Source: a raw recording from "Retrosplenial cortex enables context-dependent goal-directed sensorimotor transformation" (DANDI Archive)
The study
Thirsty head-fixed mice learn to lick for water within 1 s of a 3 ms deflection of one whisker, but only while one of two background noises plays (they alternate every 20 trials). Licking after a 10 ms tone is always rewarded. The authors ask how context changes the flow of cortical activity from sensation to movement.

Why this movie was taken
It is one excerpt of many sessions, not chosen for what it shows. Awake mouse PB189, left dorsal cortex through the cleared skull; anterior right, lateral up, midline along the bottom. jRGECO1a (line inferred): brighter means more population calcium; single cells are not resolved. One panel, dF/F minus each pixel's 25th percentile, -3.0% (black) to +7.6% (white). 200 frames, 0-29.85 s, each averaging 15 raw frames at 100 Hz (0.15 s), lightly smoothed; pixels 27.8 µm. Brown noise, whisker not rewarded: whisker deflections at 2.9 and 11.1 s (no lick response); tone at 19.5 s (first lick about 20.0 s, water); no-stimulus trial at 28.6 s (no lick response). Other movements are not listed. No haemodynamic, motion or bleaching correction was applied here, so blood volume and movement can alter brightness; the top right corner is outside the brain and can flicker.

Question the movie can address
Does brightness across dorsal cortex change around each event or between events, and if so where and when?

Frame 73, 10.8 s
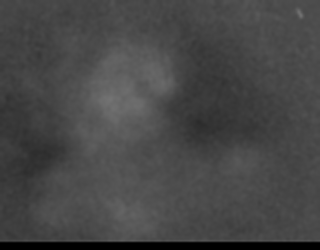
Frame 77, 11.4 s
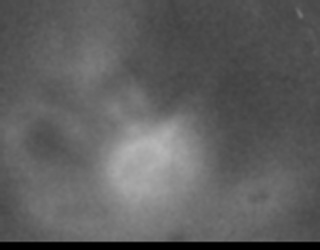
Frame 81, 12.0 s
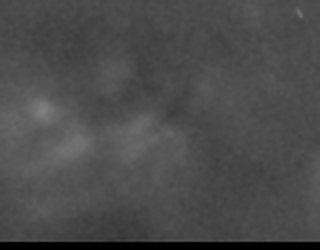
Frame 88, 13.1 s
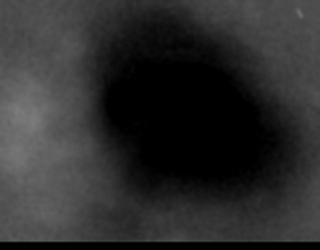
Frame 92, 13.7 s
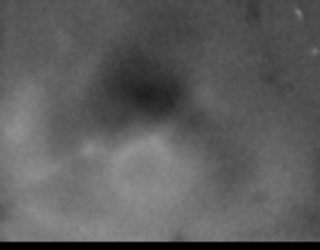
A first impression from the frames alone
A thin strip of cortex stays raised at nearly the same border while its neighbours are low. Seen: a thin bright ridge runs along the medial edge of a deep somatosensory trough at 10.2 s. A fainter streak of similar orientation lies near the same border at 13.5 s and again at 18.6 s, when cortex on either side is low. No note explains the recurrence. Inference: a border zone between body maps (for example dysgranular cortex or a particular limb or face strip) may have its own thalamic or callosal drive and escape local silencing. A fixed vessel or edge shift is the main rival, and the three positions match only roughly.

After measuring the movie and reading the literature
A thin border strip sometimes outshines both neighbours
In one mouse, a strip of cortex about 0.4 mm wide, at a border between the whisker map and a territory nearer the midline, became clearly brighter than both neighbours 8 times in three short recordings, but in only 2 of those were both neighbours low, and in only 1 of the 3 streaks first reported in this movie is it this strip.

The first reader saw a thin strip staying raised at one somatosensory border on three occasions while its neighbours were low. One of the three is at that border, and 'staying raised' fails as a rule.

At 9.9-10.35 s two patches of cortex dim, one on the whisker side and a smaller one nearer the midline, with an oblique ridge between them. At 10.2 s it is about 1.2 mm long and 0.42 mm wide and exceeds both sides by over 1%, more than any of 30 border-matched lines. But 150 ms earlier the strip was low too. The 13.5 s and 18.6 s streaks lie about 0.2 mm medial and 0.3 mm lateral and are other features. Across three recordings of this mouse, the strip rises above two low neighbours in only 3 of 33 bouts, and recovers strictly first in only 2.

The site is still worth noting. A local-correlation map made without the event frames shows a sharp border there (0.14; median elsewhere 0.77). With place and angle fixed from this movie, the strip exceeds both neighbours by 0.5% in 4 further events in one recording of the same mouse and 3 in another; about 3% of border-matched lines match its maximum in each. In 6 of all 8 events the neighbours were not both low. The other two calcium mice show the border but no convincing event at these coordinates; the tdTomato mouse shows none, with much smaller signals.

Against separateness: the neighbours explain 96-97% of the strip's variance, residual independence peaks lateral to it, and counts of frames above 0.5% are ordinary against random lines.

Could processing make it? The 22 um smoothing is far narrower than the strip; the baseline is constant within a clip. A moving front averaged over 0.15 s could smear, but the strip also appears at 50 ms a frame. Light spread through skull and depth blends neighbours and may set the width. The site was chosen for its strongest ridge in this short excerpt, so only the two held-out recordings test it. Vessel or motion is unlikely but not excluded without a calcium-free channel in this mouse.

Best account: a narrow, loosely separate strip at the border of the whisker territory. Dysgranular identity is inference from place and reported width; cause is untested. The passages of the source paper I searched do not mention it. Elongated domains between primary areas are already reported (PMC10174627); what remains is these brief events, 8 in one mouse.

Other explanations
1. No compartment: a gap between two separate local troughs, plus front edges of activity passing a border (about 30%). For: at f68 the strip is low too; 96-97% of variance shared; most bouts show no ridge. Against: the strip peaks above both sides without two-sided troughs in 6 of 8 events, and beats border-matched lines in all three recordings. 2. A narrow face or limb representation rather than dysgranular cortex: not separable here, and a form of the main explanation. 3. Vessel, skull feature or motion (about 5%). For: vessels do appear as bright lines at 17-19 s. Against: none lies on this line, it is 0.4 mm wide, changes within 50-150 ms; registration gave at most 0.75 px for f66-70, measured only on the right part of the frame. Not excluded without a calcium-free channel in this mouse. 4. Baseline offset: constant in time, so cannot make a transient ridge (under 2%). 5. Laser light: frames with laser on cortex and a margin removed; f23-26 follow a pulse aimed outside cortex by about 0.1-0.3 s, so an indirect effect on those frames is not ruled out. 6. Chance (about 5% for the border site): the likely account of the rough alignment of the 13.5 and 18.6 s streaks. Grid positions and frames are not independent, so the percentages are ranks, not p values.

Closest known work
Nearest: PMC10174627 (opened, passages), data-driven widefield calcium segmentation: highly eccentric domains lie between primary cortical areas, consistently across animals. Same: thin elongated independent calcium domains on borders. What is left: brief single events in which one such strip exceeds both neighbours at this border, in one mouse. PMC9243138 (opened, passages): mouse dysgranular region beside barrels, about 0.4 mm wide, functionally distinct, POm input; concerns nociception, no spontaneous strip in the passages read. PMC10097678 (opened, passages): proprioception mapping; names the dysgranular zone between forelimb and orofacial S1 as a candidate area 3a. PMC7179949 (opened, passages): one atlas area can hold several time courses. PMC7026117 and PMC3290658 (abstracts only): spontaneous limb/barrel motifs; S1 body maps.

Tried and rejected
My earlier reading that the strip recovers about 150 ms before its neighbours as a habit: rejected, strictly first in 2 of 33 bouts, tied in 15, later in 12, unresolved in 4. First Hessian script failed, rerun. Automatic ridge finding at f117-123 picked a vessel; those frames were read from profiles. Residual SD against offset did not peak at the strip. Dark ridges are rare everywhere, so bright-only is not special to the strip. rec_16214133 f70 and f77 first counted as repeats, then dropped as laser or post-laser frames. Number of frames >0.5% is not unusual against random lines in any recording (15-17% of lines reach it in PB189); only the maximum, the residual and the border-matched comparison are.

